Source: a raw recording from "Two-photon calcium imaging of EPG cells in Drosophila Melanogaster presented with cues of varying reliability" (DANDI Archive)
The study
The authors image EPG head-direction (compass) neurons in walking Drosophila given direction cues of varying reliability, to ask how cue reliability shapes the head-direction signal and how cues are combined and learned. EPG axons tile the protocerebral bridge, a row of glomeruli in which each half maps the full circle of directions.

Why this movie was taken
It is one of many recordings across flies and cue conditions. Here a head-fixed adult female (fly 44, 60D05/GCaMP7f) walks on an air-supported ball with a bright stripe and wind together, both in closed loop (they move with her turns). GCaMP7f brightens with calcium, a proxy for activity. Top: two-photon fluorescence, mean of 12 planes; the bridge runs across the frame. Bottom: rise above each pixel's 20th percentile in this clip; leftover brain movement also shows. 183 frames, about 0.33 s apart (3 volumes averaged), 0-59.49 s; the most-turning of three random stretches. Scale not recorded; view rotated 90 degrees, possibly mirrored. Rigid motion correction; no bleaching correction stated. Cumulative ball heading: 0 to -15 degrees by 4.5 s, +16 at 12 s, -12 at 15 s, between -10 and -22 until 42 s, -64 at 51 s, -53 at 58.5 s. How its sign relates to image direction is not stated.

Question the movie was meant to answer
Where along the bridge is EPG activity over time, and does its position or strength change as the fly turns with both cues present?

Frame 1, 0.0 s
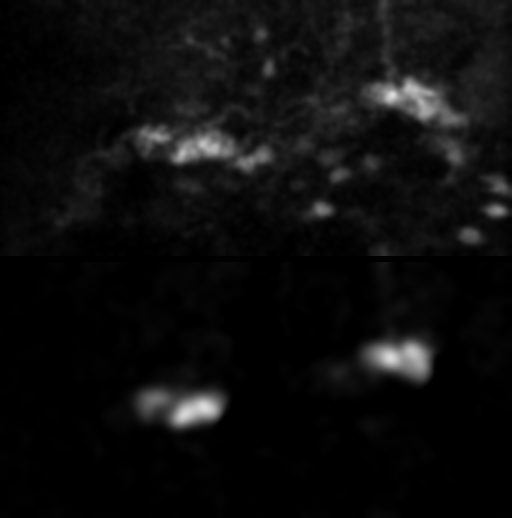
The EPG neurons form the fly's internal compass. From other work, each has dendrites in one wedge of the ellipsoid body ring and sends an axon to a glomerulus of the protocerebral bridge. Local excitation and broad inhibition sustain one activity bump on the ring, while self-motion signals rotate it and ring-neuron inputs carrying visual and wind cues anchor it. Because each half of the bridge maps the full circle, one heading should appear as two matched bumps that travel the same way along the bridge. With stripe and wind agreeing in closed loop, the recording asks whether the bumps track the fly's turns and whether their strength changes.

The compass now holds a single, well-defined heading: GCaMP7f marks one group of active neighbouring glomeruli in each half, with little signal between them. In the left-hand half, the raw fluorescence continues toward the midline, and in the right-hand half away from it, yet those flanking parts barely rise above their own baselines. Calcium is therefore elevated above baseline mainly on the corresponding side of both clusters, as expected if the two halves encode one direction. The round spots below the bridge are probably EPG cell bodies. One frame cannot show which heading this represents.

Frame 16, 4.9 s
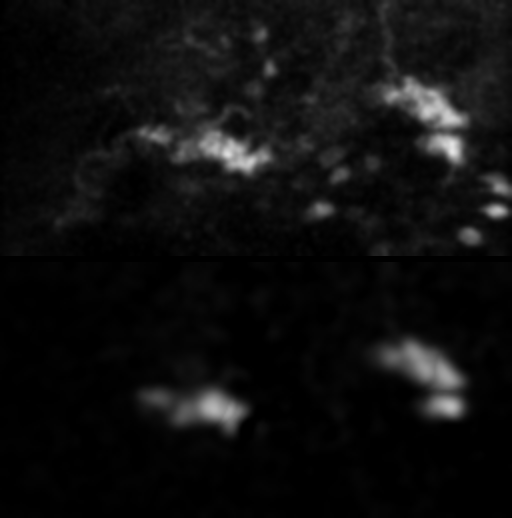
The compass bump has moved along the bridge, in the same direction in both halves as a single rotating heading signal predicts: toward the midline on the left, away from it on the right. It holds still for about 2.5 s, the leading flank then begins to brighten in both halves, and most of the shift comes between about 4.2 and 4.9 s. Trailing EPG glomeruli dim as leading ones gain calcium, including a previously faint group at the outer right that more than doubles in brightness. Cell bodies stay in place, so this is redistributed activity rather than brain motion.

The ball turns from 0 to about -15 degrees, mostly between 3 and 4.5 s, so the bump follows the turn within about a second. Probably PEN neurons, which carry turning signals, push the bump while the moving stripe and wind confirm it.

The rise looks weaker and broader, but the leading glomeruli simply have higher baselines in this display. Summed along each half of the bridge, fluorescence above its low level is about a quarter to two-fifths higher than at the start, so nothing here suggests weaker coding.

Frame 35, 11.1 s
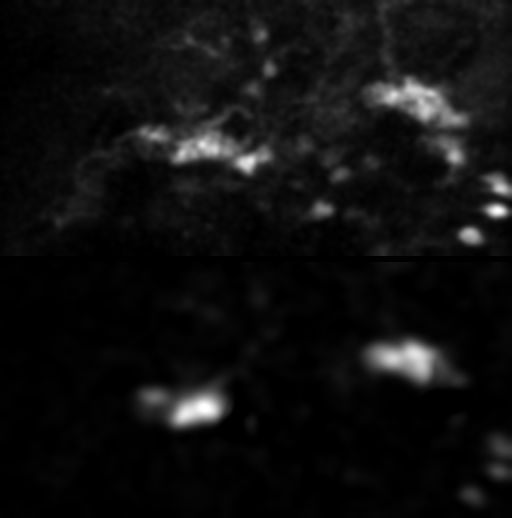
The compass bump reverses, travelling away from the midline on the left and toward it on the right, back toward the side where it began. Before that it wavers: calcium in the outer right glomeruli peaks near 7.5 s, eases by 9.2 s, and jumps up again at 9.8 s as the left bump spreads toward the midline. Both bumps then move clearly back between 10.1 and 11.1 s. The matched movement in both halves again points to one shared heading signal.

The listed ball heading stays between -15 and -10 degrees until 9 s and swings to +11 by 10.5 s, so the reversal follows the turn within about a second. Opposite turns now go with opposite bump shifts, supporting real tracking, and probably the opposing PEN population drives the bump back. The earlier wavering has no listed turn and may reflect small turns between heading samples or internal jitter.

The rise looks more compact by 11.1 s, yet each half's summed signal is little changed, so activity has been redistributed rather than strengthened. The left group nearest the midline is still about twice as bright as at the start, so it remains partly active although the rise image shows little there. The lower-right cell bodies have roughly doubled in brightness since the start, probably from somatic calcium in EPG neurons recruited by the shift.

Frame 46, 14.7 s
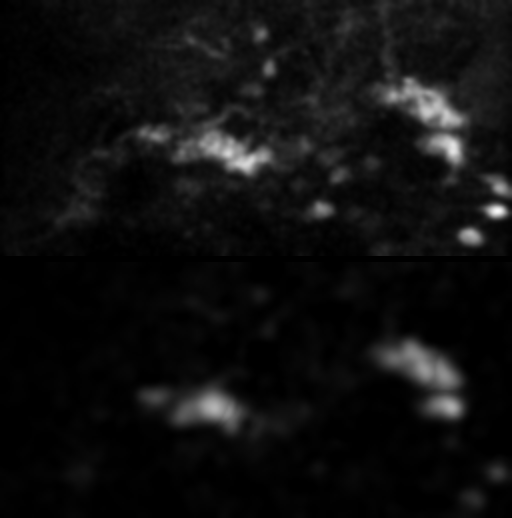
The compass bump holds its place until about 13.1 s, then swings a second time toward the midline on the left and away from it on the right. Calcium first rises faintly in the outer right EPG glomeruli at 13.4 s. By 14.7 s that group is strongly active, while the trailing edge of the right bump and the former left peak have dimmed.

The ball heading falls from +16 degrees at 12 s to 0 at 13.5 s and -12 at 15 s, so this repeats the direction of the first shift during a turn of the same sign, again with a lag of under about a second. That strengthens the case for heading tracking, probably with the same PEN population driving both shifts.

The rise again looks weaker and broader than during the hold, but each half's summed signal stays nearly the same. Higher baselines in the newly active glomeruli therefore explain the lower rise without weaker coding.

The lower-right cell bodies dim by roughly a tenth to a quarter after the outer right glomeruli fall quiet near 11 s, stay well above their starting brightness, and begin to recover as those glomeruli return. That favours slow somatic calcium in the same neurons.

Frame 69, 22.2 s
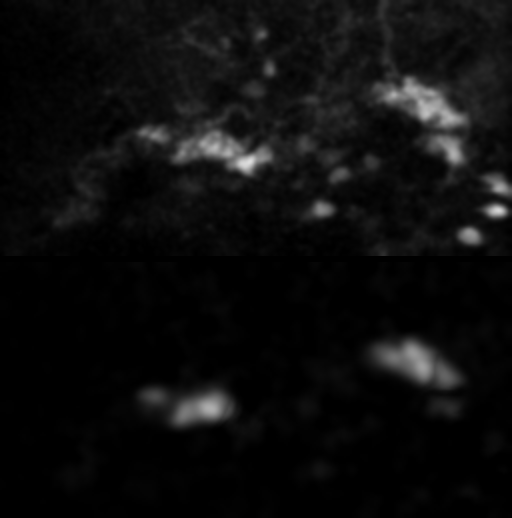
The compass bump drifts partway back, away from the midline on the left and toward it on the right, and is nearly still from about 17.7 s. Calcium in the outer right EPG glomeruli drops by about a third between 15 and 17.7 s but stays near twice its starting level, and the left group nearest the midline also stays well above its start. These flanks are still partly active, although the rise image makes them look almost quiet. Summed activity eases by roughly a tenth by 22.2 s.

The listed ball heading stays between -12 and -10 degrees from 15 to 22.5 s, so no listed turn accounts for this return. Tracking is therefore not exact: the bump settles closer to its starting side than it did at nearly the same heading around 6 s. It may have overshot under PEN drive and been pulled back by stripe and wind inputs through ring neurons, or the link between ball heading and bump position may have drifted slightly. Turns too brief for the 1.5 s heading list are another possibility. Indicator decay is an unlikely explanation, because the trailing glomeruli regain calcium as the leading ones lose it.

The lower-right cell bodies fade by 10 to 20 percent alongside the outer right glomeruli, which supports the somatic-calcium reading.

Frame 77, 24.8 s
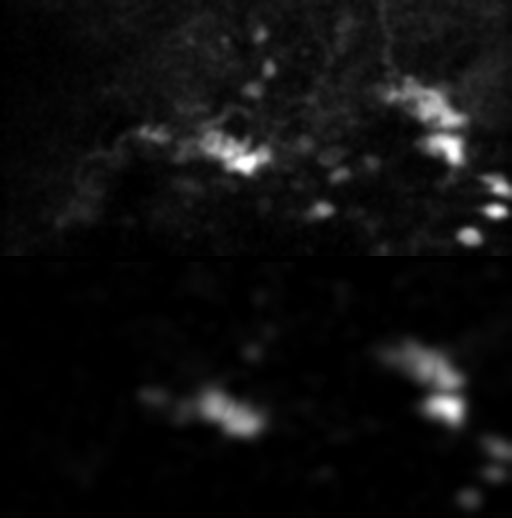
The compass bump holds its position until about 23.2 s, slips slightly backward at 23.5 s, then steps abruptly toward the midline on the left and away from it on the right, mostly between 23.9 and 24.5 s. In the backward slip both main clusters brighten as the outer right EPG glomeruli and the left group nearest the midline dim. By 24.5 s those two leading groups are strongly elevated and the trailing glomeruli have dimmed. One heading signal has therefore rotated in both halves.

The listed ball heading falls from -10 degrees at 22.5 s to -20 at 24 s, the same sign and nearly the same size as the first turn, which moved the bump by a similar distance. The step therefore fits tracking of a small turn, probably PEN-driven. The brief backward slip has no listed counterpart.

The strong leading right rise shows that movement need not weaken the signal. Three lower-right cell bodies brighten with it while a body nearer the midline does not, favouring somatic calcium from EPG neurons over whole-brain depth motion.

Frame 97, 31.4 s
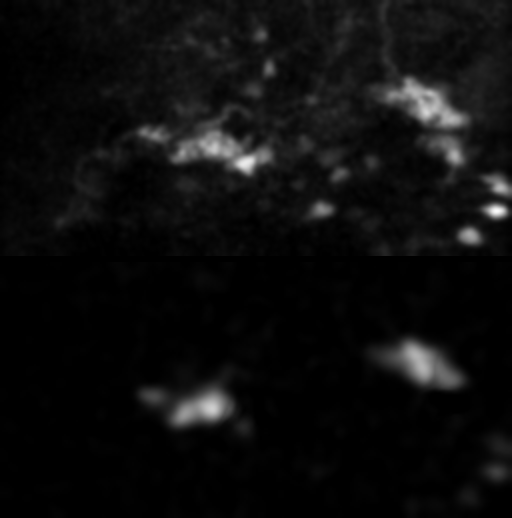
The compass bump returns to the position it held before the 24 s step, away from the midline on the left and toward it on the right. It first wavers: outer right EPG glomeruli lose some calcium by about 26.5 s, then regain it by 27.1 s as the neighbouring right cluster and the left bump's trailing side weaken. Most of the return follows between 27.8 and 29.4 s, and by 31.4 s the outer right group has fallen to about half its peak brightness.

The listed ball heading stays at -20 to -22 degrees from 24 to 27 s and turns back to -12 by 28.5 s. The stay and the return therefore both match the fly's turns, with a lag of under about a second, and the opposing PEN population probably drives the bump back. A turn of only about 10 degrees thus visibly moves the bump out and back. The smaller wavering has no listed turn.

Activity weakens a little after the return: summed signal is about 10 to 20 percent lower at 31.4 s than near 26 s. From other work, EPG bumps in the bridge are brighter during faster turning [PMC5440168], which could contribute now that the fly is turning little.

Lower-right cell bodies fade more slowly than the outer glomeruli and are still elevated at 31.4 s, consistent with slower somatic calcium decay.

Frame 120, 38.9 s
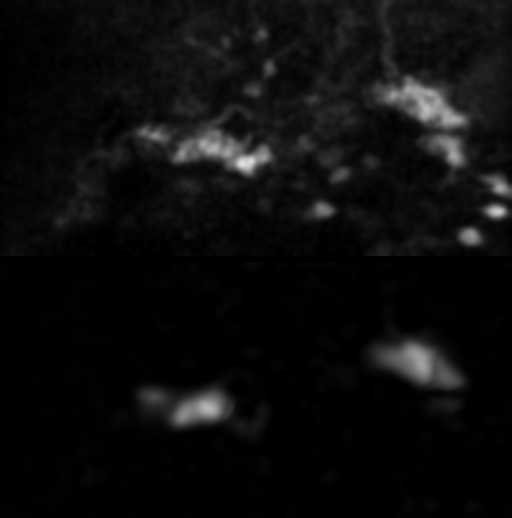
The compass holds one heading throughout this interval, with both EPG bumps staying in place, matching a listed ball heading that changes by only about 2 degrees, from -13 to -15. Recurrent excitation and inhibition could keep the bump in place while the fly turns little, and the stripe and wind probably help stop it drifting. A still bump cannot separate those contributions, so this hold is compatible with anchoring but does not test it.

The bump softens slightly late on. Calcium in the right cluster's midline-side flank is a little higher from about 35.3 s, and the peaks are a little dimmer from about 37.6 s. The outer right EPG glomeruli and the left group nearest the midline both gain a little calcium from about 37.3 s. The two leading flanks rising together suggests a very slight advance, in the direction expected from the 2-degree drift, but the main clusters have not moved.

The lower-right cell bodies go on fading until about 35 s, several seconds after the outer right glomeruli fell back, which favours slow somatic calcium decay.

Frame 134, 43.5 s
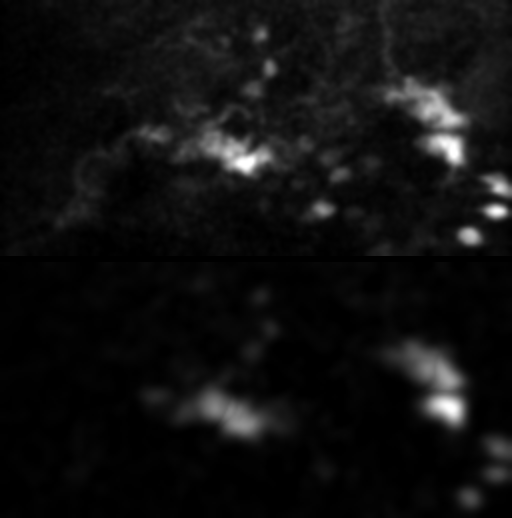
The compass bump leaves its long-held position and rotates again toward the midline on the left and away from it on the right. The EPG clusters stay put until about 40.5 s, make a brief matched excursion at 41.2 s, return by 41.8 s, then shift progressively through 42.8 and 43.5 s. The outer right glomeruli end as the strongest risers, while trailing glomeruli in both halves dim.

Between the two movements both bumps brighten at the held position: around 42.2 s the summed signal is about 30 percent above its level at 38 to 39 s. The same glomeruli are brighter than during the hold, so baseline differences cannot explain it. From other work, EPG bumps in the bridge brighten with faster turning [PMC5440168], so this may mark the fly starting to turn or walk.

The listed ball heading is -17 to -16 degrees from 40.5 to 42 s and -29 at 43.5 s. The later shift therefore fits tracking of a turn with the same sign as the first two, probably driven by the same PEN population. The excursion may reflect a small unlisted turn or internal drift.

The outer right signal fades within about 0.6 s after the excursion, so lingering calcium is a weak explanation for prolonged broad bumps. Lower-right cell bodies brighten with these glomeruli. Spots above the bridge rise too, but they tend to follow bump activity, so they may be labelled EPG processes rather than a sign of depth motion.

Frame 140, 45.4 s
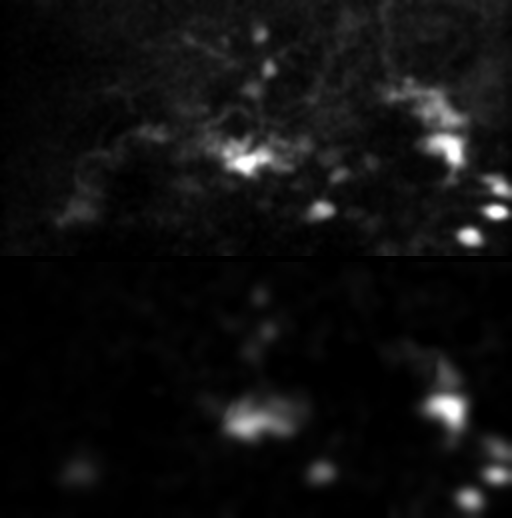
The compass bump rotates further the same way, toward the midline on the left and outward on the right, as the ball heading falls from the -10 to -22 degree band toward -64. EPG glomeruli on both sides of the shift stay active together until about 44.5 s. The trailing ones then lose most of their calcium by 45.4 s, leaving the outer right group dominant and the left peak in the group nearest the midline. That group can therefore rise well above its high baseline. Probably the same PEN population drives the shift.

A faint new rise appears at the far outer end of the left half from about 44.1 s, clearest from 44.8 s. Because each half maps a full circle, this is probably wraparound of the same heading signal rather than a second heading.

The cell body nearer the midline, unresponsive during the 24 s step, now brightens steadily while the spots above the bridge barely change. This favours somatic calcium in newly recruited EPG neurons over depth motion.

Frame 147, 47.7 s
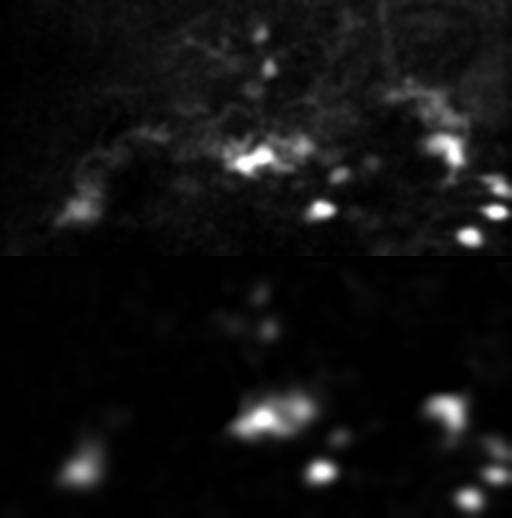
The compass bump keeps rotating the same way and now wraps round the ends of the map. In the left half, the EPG group nearest the midline stays strong while the far outer glomeruli gain calcium steadily, most clearly from 46.4 s. In the right half, the outer group stays active, the last rise in its trailing flank is gone by 47.1 s, and a new focus grows from 46.1 s just beside the central cluster, probably in the innermost right glomeruli. This matched gain at the start of both half-maps strengthens the wraparound reading: four active sites, but one heading.

The listed heading falls toward -64 degrees by 51 s, so continued PEN drive probably explains the slow handover. Leading glomeruli gain calcium before the outer right group fades much, so the bump straddles both ends without overall weakening.

The cell body nearer the midline brightens further, and a smaller neighbour begins to rise, consistent with newly recruited EPG neurons. An adjustment: part of the central rise I assigned to the left half at 45.4 s may already have been innermost right.

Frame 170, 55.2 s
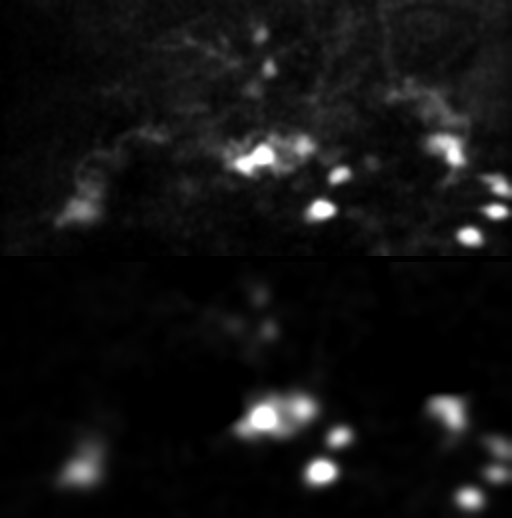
The compass advances a little further until about 51 s, with the bump straddling the ends of the map and four matched sites active, then slides back and returns. Between 52.0 and 53.0 s the far outer left and innermost right EPG glomeruli lose much of their calcium, while the trailing flanks of the outer right group and of the left group nearest the midline regain it. By 53.9 s both trailing flanks are nearly quiet again, and by 54.6 s the leading sites have recovered. Four sites changing in step support the wraparound reading: one heading slid back, then returned.

The listed ball heading makes the same journey: from -53 degrees at 48 s to -64 at 51 s, back to -43 at 52.5 s, and out to -59 at 54 s. The slide is therefore tracking of a quick turn and counter-turn, with a lag of under about a second and probably driven by the two PEN populations in turn. No internal drift or cue correction is needed to explain it.

The smaller cell body near the midline brightens gradually, dips by about a seventh between 51 and 53 s, and recovers by 54.6 s, while its larger neighbour dips by only about one twentieth. Somatic calcium probably accumulates slowly and only partly follows brief shifts seen in the axons.

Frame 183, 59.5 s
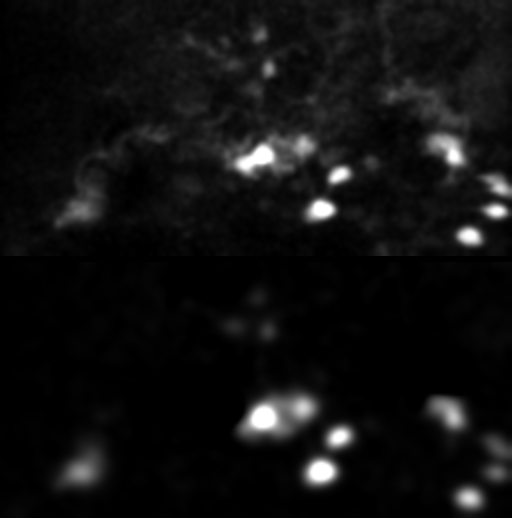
The compass keeps its new heading to the end of the clip, with one bump still straddling the ends of both half-maps. The EPG balance rocks slightly: at 55.9 s the far outer left and innermost right glomeruli are dimmer while the outer right group is a little brighter, and by about 57 s this has reversed. The listed ball heading is -51 degrees at 55.5 s and -55 at 57 s, so this small rocking has the sign and timing expected of tracking.

The heading ends at -53 degrees, 11 short of its furthest point at 51 s, yet the bump sits at least as far along as it did then. Turns of about 10 degrees moved the bump visibly earlier, so a small shift in the link between ball heading and bump position is likely, as seems to have happened around 17 s. Recurrent activity, probably with stripe and wind input, could sustain the hold.

Summed activity falls by about a fifth over the last 4 s, mainly in the outer right, far outer left and part of the left midline group, while the brightest sites barely change. With the fly turning little, this may be the quieter bump of a steady fly rather than poorer coding. The smaller cell body near the midline brightens until about 57.5 s and then levels off, while the lower-right ones fade a little, consistent with slow somatic calcium following the earlier rotation.

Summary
EPG neurons hold heading as one activity bump on a ring. From other work, recurrent excitation and inhibition sustain it, turning signals (probably PEN neurons) rotate it, and visual and wind inputs anchor it. Their axons repeat the map in each half of the bridge, so one heading appeared as matched bumps that moved almost perfectly together.

The bumps shifted toward the midline on the left and outward on the right by 4.9 s, back by 11.1 s, and out again by 14.7 s, as the ball turned one way, the other, then the first way. They drifted partway back by 17.7 s with no listed turn. They stepped out near 24 s and returned by about 29 s as the fly turned 10 to 12 degrees and back. After a long hold and a brief excursion at 41.2 s, a large turn carried the bump onward from 42.8 s. By 47.7 s it wrapped round the map's ends, giving four sites but one heading. It stayed there to 59.5 s apart from a slide and return around 52.6 s that matched a 21-degree turn and a 16-degree counter-turn.

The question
The movie largely answers the position part. EPG activity occupies corresponding glomeruli in both halves and follows the fly's turns: bump position correlates with ball heading at about -0.95 in each half, with a lag of roughly 0.6 to 1 s that includes indicator and sampling delays. The 0.0, 11.1, 24.8, 45.4 and 55.2 s frames show the main positions. The same fly's bump moves the same way for the same turn sign in a recording with the stripe alone. Tracking is not exact: the bump shifted at 15 to 17.7 s and wavered near 7, 9.8 and 41.2 s without a listed turn.

Strength changes modestly. Apparent weakening during shifts came from higher baselines in the newly active glomeruli, since summed signal did not consistently fall. Allowing for bump position, summed signal is somewhat higher when the fly turns faster (correlation about 0.5), in line with other work [PMC5440168]; it was about 30 percent higher at 42 s than during the preceding hold. With both cues always present, this clip cannot show what either contributes.

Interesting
First, the link between ball heading and bump position is not fixed. The bump settled nearer its starting side at 18 to 22 s than at nearly the same heading around 6 s, and ended at least as far along as at 51 s although the heading was 11 degrees short. This could mean cue anchoring correcting an overshoot, slow drift, or turns missed by the 1.5 s heading list. Confidence is low to moderate; compare full-rate ball data with bump phase, then remove or rotate each cue.

Second, EPG cell bodies follow axonal calcium slowly. Two near the midline brightened strongly from about 44 and 46 s as end glomeruli were recruited, and lower-right ones lagged their probable glomeruli; smoothing a matching glomerulus over one to four seconds reproduces each body's time course closely. The smaller midline body dipped by about a seventh around the 52.6 s slide. Confidence is fairly high that this is calcium, because different bodies follow different glomeruli, which shared depth motion would not produce. Single-cell labelling would confirm the pairing.

Third, the left group nearest the midline and the outer right group looked quiet in the rise image around 18 to 22 and 31 s yet were still near or above twice their 0 s brightness. They were partly active, hidden by a baseline set while they were often active. Confidence is high; a baseline taken from a recording covering all headings would show the full bump.

